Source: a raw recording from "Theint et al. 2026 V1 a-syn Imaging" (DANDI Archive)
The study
Lewy body dementias involve alpha-synuclein aggregates in cortical neurons and impaired visual perception. Thy1-jRGECO1a mice were injected in primary visual cortex (V1) with alpha-synuclein pre-formed fibrils, which seed aggregates, or a control solution, then imaged awake through a cranial window over the following months.

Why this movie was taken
It is one of many recordings collected to compare spontaneous and visually evoked activity; it was not chosen for what it shows and may be uneventful. The mouse is awake and head-fixed, 2 months after injection; which injection it got is not stated. Two-photon imaging of upper-layer V1. jRGECO1a brightens in neurons and their processes when they fire; it does not report aggregates. Left: fluorescence, fixed contrast. Right: same field, rise above each pixel's 30th percentile (dF/F), smoothed, black 0% to white +62%; faint flickering grain is photon noise. By protocol, gratings drifting in one of 8 directions were shown to the opposite eye for 1 s, with 3 s of gray between; onsets and directions are unknown. 150 frames, 0 to 59.6 s, each averaging 4 raw frames (10 Hz), so 0.4 s apart. Pixels 1.1 µm. Sideways motion was aligned, motion in depth remains; bleaching is uncorrected. The picture may be rotated or mirrored.

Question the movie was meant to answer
Which neurons or processes change in brightness while gratings are shown, where and when, and is there any pattern in time?

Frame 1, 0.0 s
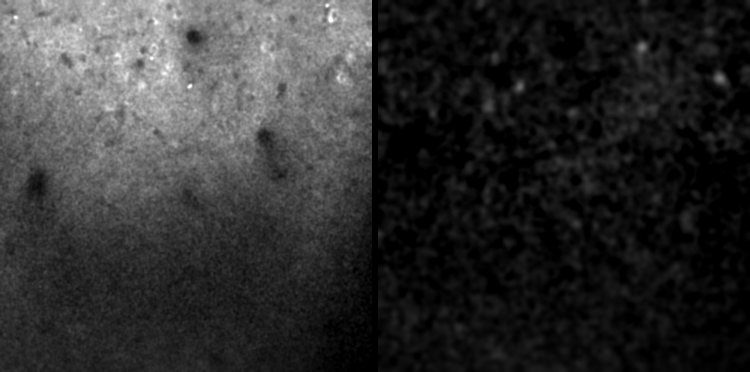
Upper-layer V1 is a mesh of excitatory neurons in which Thy1 drives jRGECO1a, so what glows here is mostly neuropil, the packed dendrites and axons, with scattered cell bodies set in it. Some bodies show as bright rings, because the sensor stays largely out of the nucleus. The larger dark patches are probably blood vessels cut across or obliquely, and the small dark holes probably unlabelled cells. The tissue dims strongly across half the field, perhaps shaded by a surface vessel or tilted out of the focal plane, so silence there will be weak evidence.

When a neuron fires, calcium enters through voltage-gated channels, binds the sensor and brightens it within tens of milliseconds. In V1 cells of Thy1-jRGECO1a lines, fluorescence then halves in about 0.1-0.2 s after the last response peak (PMC6181368), so a cell can go dark between two frames and a signal lasting several frames suggests repeated spiking. In mouse V1 generally, many of these cells prefer particular grating directions, so repeated 1 s gratings should recruit different subsets about every 4 s, on top of spontaneous and arousal-linked firing. Seeded alpha-synuclein might alter that balance, but this mouse's injection is unknown.

At this moment the network is near baseline: only a few soma-sized or smaller spots in the brighter tissue rise modestly above their own resting level, possibly a few active cells or processes, with no shared neuropil rise. One frame cannot tie them to a stimulus.

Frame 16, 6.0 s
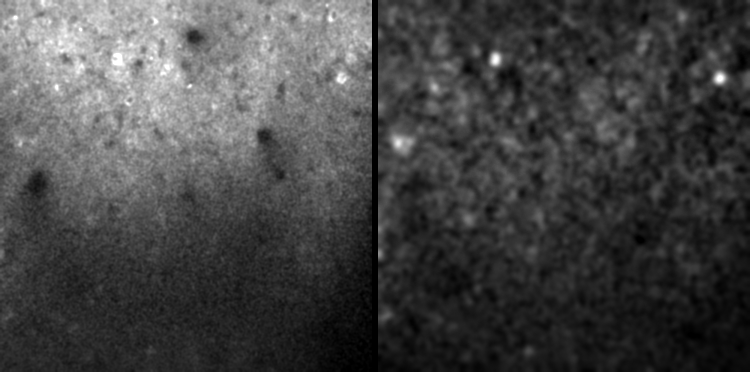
By 6.0 s the network has moved from sparse firing into a shared rise: many dendrites and axons are active together across much of the field, while three separate neurons rise far more and are probably firing strongly. The neuropil had already stepped up at 5.2 s and peaks now, about 13% above rest.

Before this, activity moved among single cells. The tissue was almost silent at 2.0 s and lifted only weakly by 3.2 s, when one cell in the bright tissue lit with a weaker neighbour. Another cell, about 30 µm from it, burst at 4.4 s together with a more distant one; the distant cell was strongest at 5.2 s, and the first fired again at 5.6 s. Separate peaks 1.2 s apart mean separate bursts in that neuron, one before the shared rise and one inside it.

The brightest cell now near the earlier one is a different neuron, roughly 20 µm away. The active cell on the opposite side of the field was already modestly raised at 0.0 s, so it has been recruited again.

A grating could drive this combination, but so could arousal or movement. One such episode cannot establish a 4 s rhythm.

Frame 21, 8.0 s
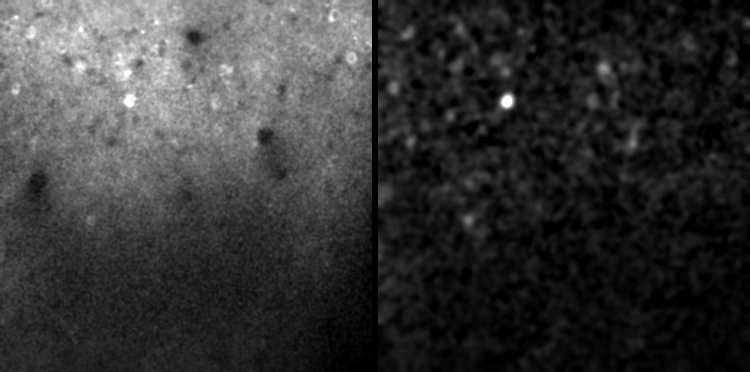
The shared neuropil rise is subsiding, and firing is now led by one neuron. This is the cell that burst at 4.4 and 5.6 s; it was dim at 6.0 s, brightened strongly by 7.6 s and remains bright at 8.0 s, so it has been recruited a third time, now for a longer burst. A weaker spot beside it rose at 7.6 s and is already fading.

The three cells active at 6.0 s did not stop together: one was clearly weaker by 6.4 s, while the other two stayed bright until then. One of these, about 50 µm from the current active cell, then disappeared within 0.4 s. Calcium clearance could do that, but the tissue also moved in depth at 6.8 s, when small constant bright specks, probably indicator held in lysosomes (PMC6181368), almost faded from view. A cell at the edge of the dim tissue stayed raised from 6.4 s through this excursion, which favours sustained firing.

Neuropil was still raised by about 9% when this burst began at 7.6 s and only roughly halves by 8.0 s. The burst therefore rides on the end of the shared episode, which has lasted nearly 3 s, longer than a 1 s grating alone would predict.

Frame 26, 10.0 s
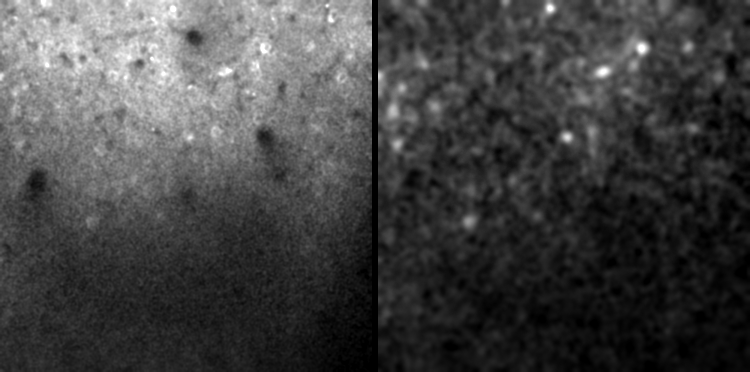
The network enters a second shared rise at 10.0 s, when neuropil across the brighter tissue lifts together within 0.4 s, from about 3% to 13% above rest, and several separate neurons brighten. It comes 4.0 s after the first rise peaked at 6.0 s, matching the grating cycle, but that first rise had begun earlier, at 5.2 s, and the near-silence at 2.0 s does not fit. The small constant specks that gauge depth change little in this step, so most of the lift is probably firing, driven by a grating or by arousal.

Before this, activity passed between cells. The leading neuron stayed bright through 8.8 s, faded at 9.2 s and was nearly gone by 9.6 s, as expected when firing stops and calcium is cleared. A neighbour about 30 µm away was raised from 8.4 to 9.2 s, so the two were active together; two more distant cells rose at 8.8 s and peaked near 9.2 s. Of the cells now bright, one was already rising at 9.6 s.

The cell at the dim tissue's edge peaked at 8.4 s, fell by 8.8 s without vanishing, and is rising again now, which fits continued firing with a second burst beginning.

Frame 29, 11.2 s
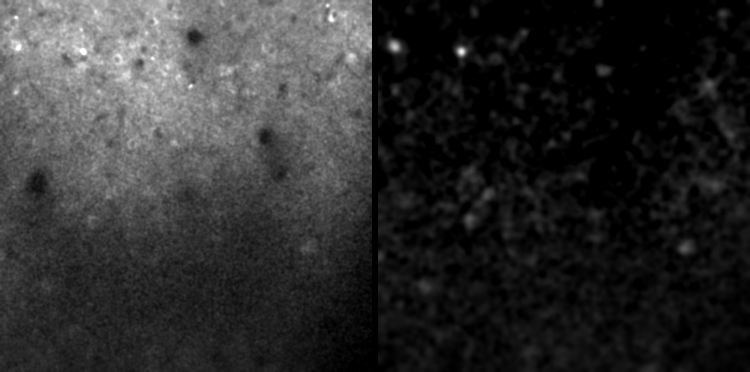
The shared activation peaks and ends within this interval: neuropil rises further at 10.4 s, to nearly 20% above rest, is falling by 10.8 s and is gone by 11.2 s. An episode of roughly 1 s would suit a grating response, but spontaneous or arousal-linked firing could last as long.

The peak is probably real firing. Several cell bodies held their outlines from 10.0 to 10.4 s while three neurons brightened sharply. One is the cell at the dim tissue's edge; another is the cell across the field that fired strongly at 6.0 and 6.4 s, so at least this neuron has joined both shared rises. The neurons then diverge: two fade by 10.8 s while others stay bright, as expected if their bursts end at different times.

The last step also looks mainly neural. Still-bright cells almost vanish within 0.4 s, but this sensor halves in 0.1-0.2 s in V1 neurons of such mice (PMC6181368), and the constant specks that gauge depth stay as sharp as before. The firing therefore probably stops together, as it would when a common drive ends. Of two cells now bright, one was already raised at 10.8 s; the other appears at 11.2 s and is probably a new burst.

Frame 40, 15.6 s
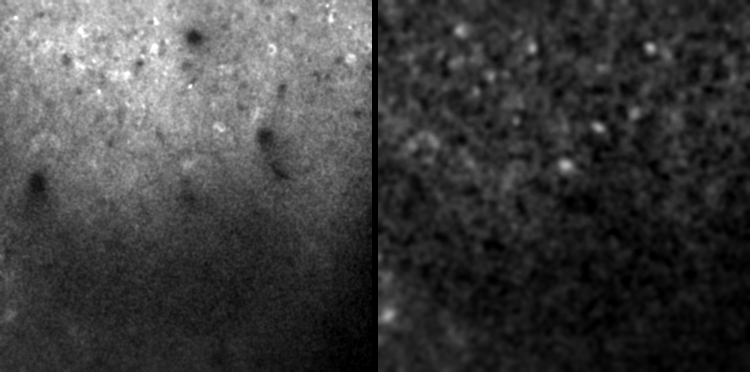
The network returns to sparse firing, then enters another broad rise: by 15.6 s the neuropil is lifted about 10% across most of the brighter tissue and several scattered neurons are raised, including one in the dim tissue near the field's edge that was already active at 15.2 s. A fine dark line, probably a small vessel, has come into view beside a larger dark patch, so the tissue has shifted in depth and part of this diffuse lift may not be firing.

Before that, activity passed from one cell to a close neighbour at 12.0 s, then to a scattered group at 12.4-12.8 s. The cell across the field that joined both earlier shared rises is raised from 12.4 s, peaks near 12.8 s, weakens, and strengthens again at 14.0 s. Around 13.2-13.6 s the neuropil sank about 5% below its usual level while single cells still stood out.

Neuropil then climbs back by 14.0-14.4 s, 4 s after the second episode. The final level is low, but it starts below rest, so the step is about 9% and the same cell brightens with it. This supports the 4 s spacing more than its faint appearance suggests. The rise at 15.6 s is off that beat, so spontaneous or arousal-linked activity also contributes.

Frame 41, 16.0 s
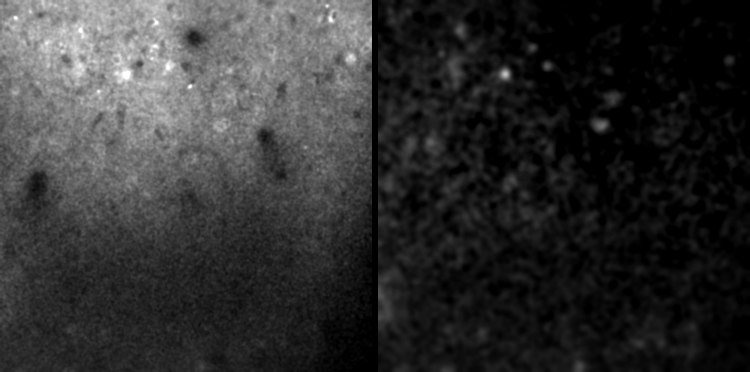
The broad rise collapses within 0.4 s, through some mixture of firing that stops and tissue that moves in depth. jRGECO1a in V1 neurons of Thy1 mice halves in 0.1-0.2 s (PMC6181368), so calcium clearance could account for the speed. The neuropil, however, drops unevenly, almost to black over one side of the bright tissue while a weak lift remains on the other. The fine dark line has given way to the broader dark band usually seen leading from the larger patch, and small constant specks have sharpened, so the plane has moved back toward its usual depth.

The strongest cell at 15.6 s and the one in the dim tissue both vanish, so neither decay can be timed. Another neuron stays raised, but as a broader, fainter ring, consistent with residual calcium or weaker firing. One cell in the brightest tissue now stands out as a compact bright body, through new firing or better focus; it had also been raised at 15.2 s, which makes renewed firing plausible.

Because movement accompanied both its start and its end, the 15.6 s rise should count little for or against any rhythm.

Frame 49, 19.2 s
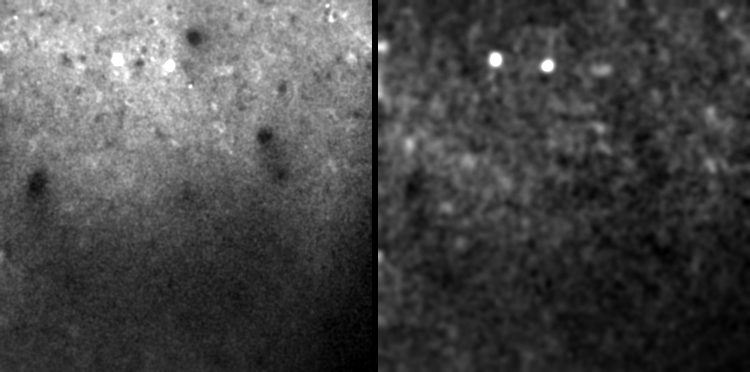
The network falls almost silent, then enters another shared rise, with two neurons firing strongly. Neuropil is nearly dark at 17.2 and 17.6 s, lifts by about 9% at 18.0 s and is stronger at 19.2 s. Small constant specks blur at 18.0 and 18.4 s, so the onset coincides with movement in depth, but they are sharp again at 18.8 and 19.2 s while the neuropil is still higher, so most of the later rise is probably firing.

Within the last 0.4 s, two separate cell bodies on either side of a small dark patch, near the largest cluster of visible cells, go from little signal to the brightest in the field. Their filled, compact shapes and large rises favour bursts of spikes. One of them was among the three neurons active in the first shared rise at 6.0 s; the other was modestly raised at 17.2 s and dark at 17.6 s. Both are therefore probably recruited again. A different cell, across the bright tissue, stood out at 18.8 s and is much weaker by 19.2 s, as clearance after a brief burst would look.

The onset at 18.0 s continues the spacing of 6, 10 and 14 s, so a grating cycle becomes more plausible. Silence at 2 s and the off-beat rise at 15.6 s still leave arousal or spontaneous activity open.

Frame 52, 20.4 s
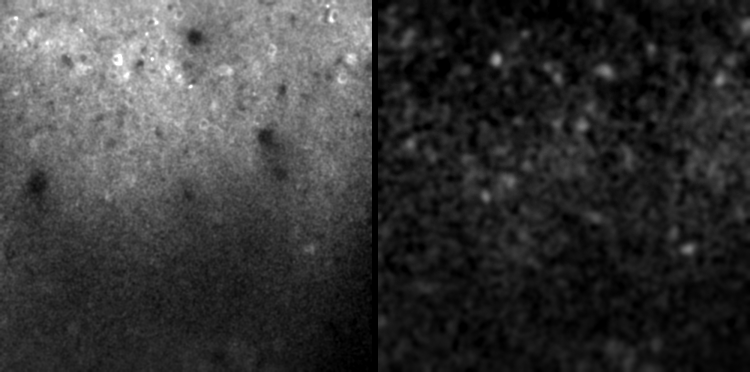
The shared rise lasts until 20.0 s and then collapses to well under half its peak, leaving a few weakly raised cells. The two leading neurons stay strongly bright through 19.6 s, so their signal outlasts one frame as a burst should, but they do not stop together. One has faded to a ring around a darker nucleus by 20.0 s while its partner is still bright; by 20.4 s the partner too is only a faint ring. Their outlines remain visible, so calcium clearance explains these falls better than a change of plane.

Neuropil reaches its highest level of this episode at 20.0 s, when a cell across the nearby vessel brightens and a body appears in the dim tissue. It then falls from about 17% to 6% above rest in 0.4 s while vessels and cell outlines hold, which is within the sensor's recovery speed and suggests that shared firing ended abruptly.

From 18.0 s the rise spans about 2 s and is strongest in its second half. A 1 s grating alone would not obviously last that long, so a spell of arousal or spontaneous activity probably extends it.

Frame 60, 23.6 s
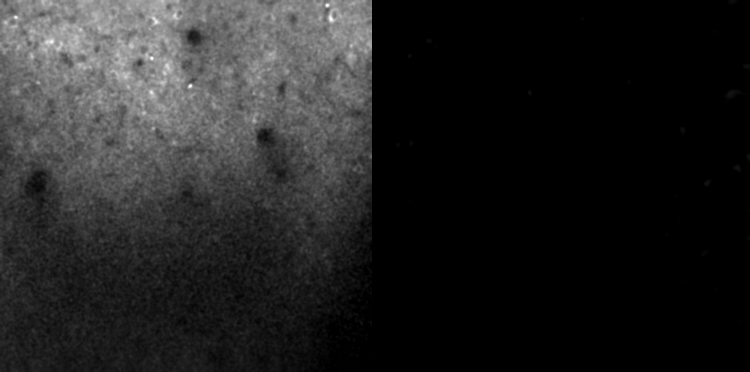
The network passes through a sparse burst and a modest shared rise, then neuropil activity probably sinks below its usual level. At 23.6 s nearly the whole field, dim tissue included, is about 10% below rest. Small constant specks are at least as bright and sharp as before, which argues against lost focus or a dimmer beam. With their calcium low, many cell outlines fade into the neuropil.

Earlier, one of the two leading neurons of the 19.2 s burst fires again: its ring fills and brightens sharply by 20.8 s, stays strong at 21.6 s and is weaker by 22.0 s. A signal held for about a second implies repeated spikes, followed by calcium clearance. A second neuron about 120 µm away brightens with it, is lost by 21.6 s, then returns at 22.4 s, so it was probably recruited twice.

Neuropil lifts by 5-8% at 22.0-22.8 s, extending the 6, 10, 14 and 18 s spacing and favouring gratings. The dim tissue lifts too, but that does not argue against firing: in V1, neuropil patches fluctuate together over at least 200 µm and respond reliably to gratings (PMC5519560). By 23.2 s only patches and different cells remain raised.

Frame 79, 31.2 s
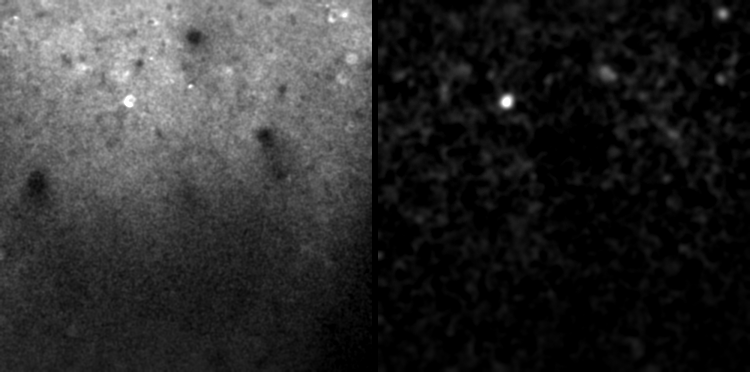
The network stays mostly quiet, and by 31.2 s one neuron fires strongly while the neuropil rises little. This is probably the cell that led at 8.0 s. It was beginning to rise at 30.8 s and is now a bright ring with a darker nucleus, as expected when a burst of spikes loads its cytoplasm with calcium. Three or so other cells are modestly raised.

At 25.6-26.4 s the neuropil lifted by about 5% and a few neurons brightened. The cell across the field that joined the 6 and 10 s rises and strengthened at 14 s fired again, clearest at 26.4 s. That timing fits the earlier 4 s spacing. By 26.8-27.2 s nearly the whole field fell below its usual level, as at 23.6 s, and fell further at 28.4 s. Constant bright specks stay in view in these dips, so reduced neuropil activity is more likely than lost focus. The lift at 28.8 s is mostly recovery from the last dip.

The rise at 30.0 s is only about 3-4%, so a grating response there, if any, was weak. A 4 s rhythm in which size varies from cycle to cycle remains possible, since different directions drive different cells.

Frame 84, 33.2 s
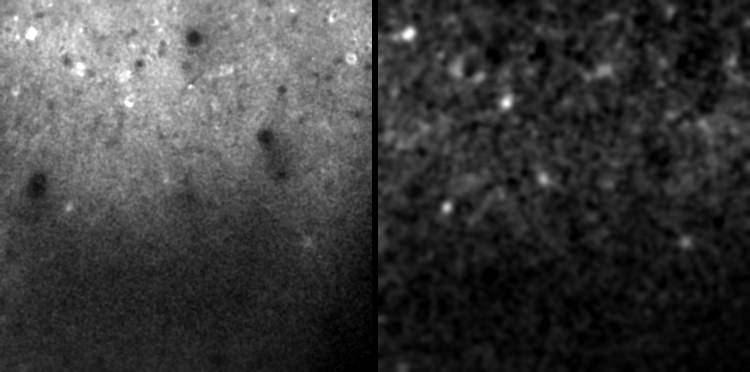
The network moves from one dominant neuron to a small, changing group, and by 33.2 s a modest shared rise lifts neuropil across much of the bright tissue. The neuron that led at 31.2 s almost vanishes by 31.6 s as its ring is lost. Constant bright specks blur in the same step, so movement in depth contributes, although calcium could also clear that fast. It returns strongly at 32.4 s with a neighbour about 30 µm away. These are the two cells that were bright side by side at 8.4 s, so this pairing has recurred, as shared input or a local connection could produce. The leader's ring stays visible while its signal falls through 32.8 and 33.2 s, with spiking probably winding down rather than stopping at once; the neighbour weakens by 32.8 s.

At 33.2 s a distant cell body brightens sharply, probably from a burst. Two weaker spots appear near the dim tissue, joining one raised since 32.8 s. The specks are blurred at 32.8 s and still weak at 33.2 s, so focus may contribute to all of these.

The weak lift at 32.0 s is off the earlier spacing, and the one now comes 0.8 s before 34 s while the plane is displaced, so neither is a clean test of a 4 s pattern.

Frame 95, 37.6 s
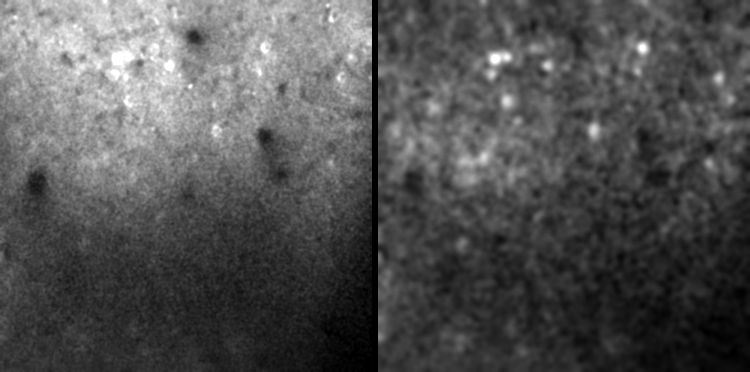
The network goes through a shared rise near 34 s and one neuron's intense burst, then to its broadest activation so far. At 34.0 s neuropil steps up to about 12% above rest, and the cell across the field that fired at 6, 10, 14 and 26 s fires again through 34.4 s, so this neuron keeps returning on the 4 s beat. The leader of 31.2 s had burst once more at 33.6 s. Neuropil stays raised to 36.0 s, but constant specks nearly vanish at 35.6 s, so that part is confounded by movement in depth.

The leader fires again from 36.4 s, first with a cell about 75 µm away that also accompanied it at 4.4 s. By 36.8 s it is by far the brightest cell while surrounding neuropil is low, so it probably fired many spikes without network-wide drive. It is a weaker ring by 37.6 s. The distant cell of 33.2 s vanished and returned at 35.2 s, both times with the plane displaced, so its "burst" may have been partly focus.

By 37.6 s a tight group about 50 µm from the leader brightens with several distant neurons, and neuropil jumps from 5% to 20%. The specks are near their usual sharpness, so most of this is probably firing. It begins just before the expected 38 s response, which a grating or arousal could explain.

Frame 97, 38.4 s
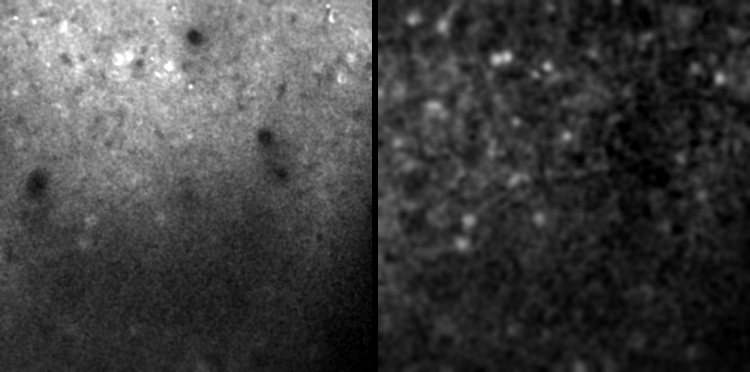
The broad rise reaches its peak at 38.0 s, more than 20% above rest and the strongest so far, then halves by 38.4 s, leaving several raised neurons. Its peak falls where the 4 s spacing predicts a response. The recurrent cell across the field is active with it at 38.0-38.4 s, as it was at 6, 10, 26 and 34 s. That adds support for gratings, although the rise began by 37.6 s and arousal could enlarge it.

At 38.0 s the leader of the tight group stays bright and a nearby neuron strengthens with its body still in view, so both were probably firing. Both then weaken while remaining visible, as early calcium clearance would look, although their neighbours change.

Two cells bright at 37.6 s weaken or lose their outlines by 38.0 s, and neuropil drops first around the vessels, then more widely. Constant specks soften slightly over these frames, so a small tilted shift in depth may shape this pattern, but firing that ends at different times would do the same. By 38.4 s two bodies newly appear near the dim tissue beside one raised since 37.6 s, and faint thin lines, perhaps dendrites or axons, come into view. Their firing is uncertain because the plane has moved a little.

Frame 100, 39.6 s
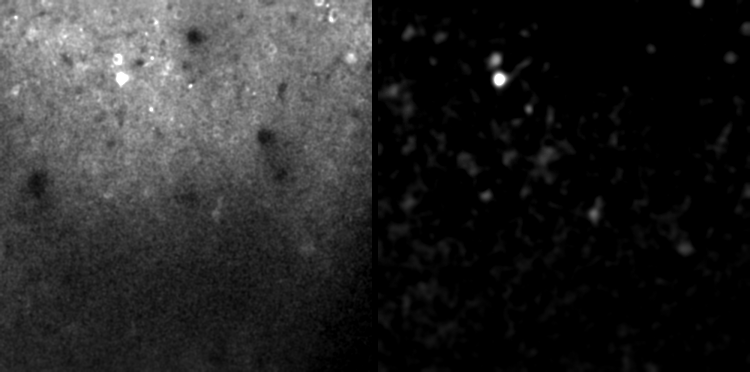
One neuron fires a strong burst as the shared activity around it ends. Neuropil rebounds to about 18% above rest at 38.8 s, a second peak of the 38 s episode, then falls to 5% at 39.2 s and below rest by 39.6 s. Against that fall the neuron lights up at 39.2 s and is stronger and more compact at 39.6 s, so a general brightening cannot explain it; spikes filling its cytoplasm with calcium are the likely cause. A thin process leading from the body is also raised, probably a dendrite that spikes have spread into. Its close neighbour, a ring around a darker nucleus, rises more weakly; this is probably one of the two cells that burst at 19.2 s.

At 38.8 s another neuron across the bright tissue flares, then persists as a fading ring, as calcium clearance would look. A cell in the dim tissue is very bright then too, stays strong to 39.2 s and weakens by 39.6 s. Three frames of decline in one place are better explained by a burst than by focus.

The drop at 39.6 s reaches the dim tissue, but constant specks are sharper, not weaker, so it is probably a real fall in neuropil activity after a strong episode.

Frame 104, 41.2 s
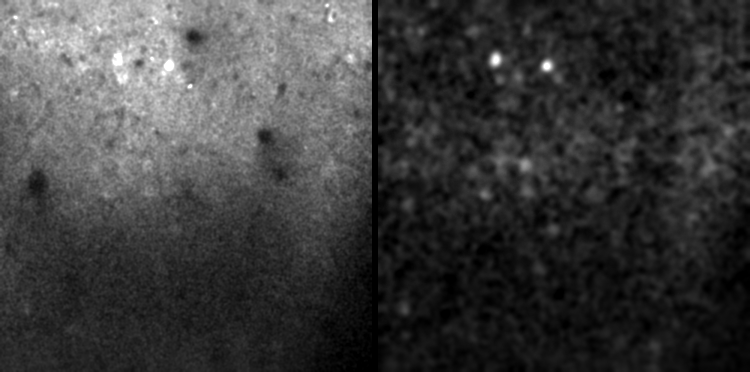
Local firing passes from one neuron to its neighbours as the neuropil sinks and rebounds. The neuron that burst at 39.6 s falls only slowly through 40.0 and 40.4 s relative to its surroundings, with its body still visible, which suggests spiking that tapers off.

Around it, neuropil drops to about 15% below its usual level at 40.4 s, dim tissue included. Vessels, rings and small constant specks all hold, and the specks are at their sharpest, so neither a depth shift, a dimmer beam nor absorbing blood explains this simply. A real fall in neuropil activity is more likely, perhaps network suppression after the strong 38 s episode.

The close neighbour, still a ring, rises at 40.8 s and is intensely bright by 41.2 s. A second cell across the small dark patch fills sharply within that last 0.4 s. These are the same two neurons that burst together at 19.2 s. Their repeat as a pair, far above the surrounding lift, makes joint bursts likely and suggests shared input or shared tuning.

Neuropil climbs at 40.8 s and again at 41.2 s, from well below rest to about 9% above. Much of this is recovery, and it starts before the expected 42 s response, so by itself it is weak evidence for gratings.

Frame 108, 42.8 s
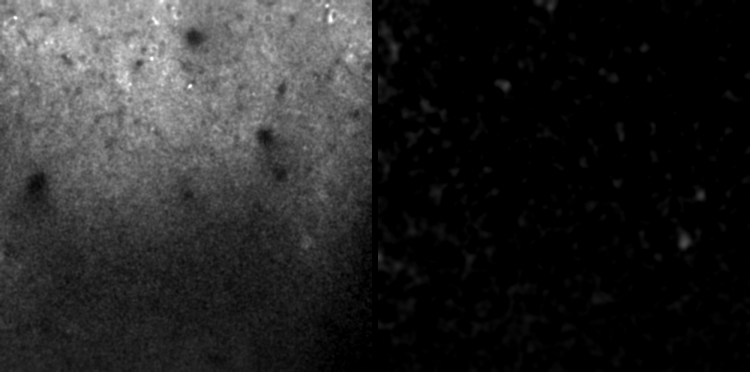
The shared rise continues through 41.6 and 42.0 s, then gives way to another field-wide dip at 42.8 s. The two neurons firing at 41.2 s stay strong but slightly weaker at 41.6 s, then shrink to faint rings by 42.0 s. Constant specks do not change in that step and the sensor can recover within 0.4 s, so the bursts probably ended within 0.4 s of each other. A cell near the dim tissue brightens sharply at 41.6 s. Two others at the dim tissue's edge appear at 42.0 s, stay raised at 42.4 s and weaken by 42.8 s. One of them is the dim-tissue neuron that burst at 38.8 s, so renewed firing is likely.

By 42.8 s nearly every region, dim tissue included, falls below its usual level although the main vessels and specks stay sharp. This probably reflects lower neuropil activity. Similar dips at 23.6, 26.8-27.2 and 39.6-40.4 s also followed lifts within about 2 s, as expected if shared excitation is followed by suppression, though a behavioural change could link them as well.

Neuropil is raised at 42.0 s, when the 4 s spacing predicts a response, but it had risen by 41.2 s and is falling by 42.4 s, so this cycle fits only loosely.

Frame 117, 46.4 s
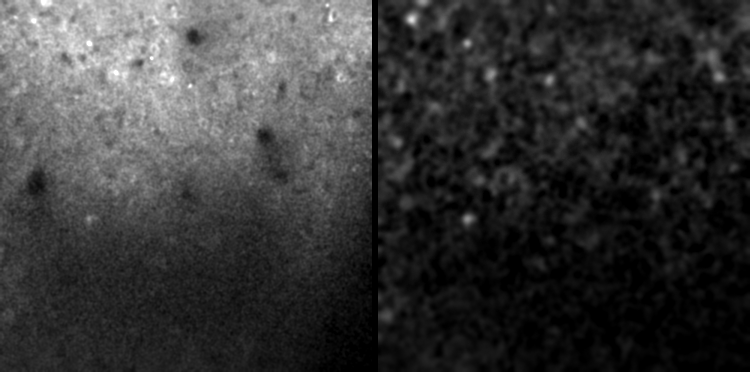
Several neurons fire strongly while neuropil activity swings up and down across the field. The dip deepens at 43.2 s, gives way to a lift at 44.0 s, returns at 44.8 and 45.2 s, then reverses by 45.6 s, reaching even the dim tissue. A reversal within 0.4 s is faster than blood-volume changes usually are, and constant specks stay equally sharp from 44.0 to 45.6 s, so movement in depth is unlikely too. Synchronous changes in neuropil firing fit best.

At 44.0 s three well-separated cell bodies rise far above this lift, so bursts of spikes are likely; one has a thin raised process, probably a dendrite. It stays bright at 44.4 s, but by 44.8 s at most faint traces remain, as calcium clearance would look.

By 46.4 s two cells already raised at 45.6 s, including one at the dim tissue's edge also raised at 44.0 s, stand out more. That edge cell had taken part in the 10 s rise. Other cells join them. The specks soften at 46.0 s, so focus may help some of these appear.

Neuropil rises by more than 10% from the dip to 45.6-46.4 s, where the 4 s spacing predicts a response. The smaller 44.0 s lift is off that beat, so spontaneous activity is present as well.

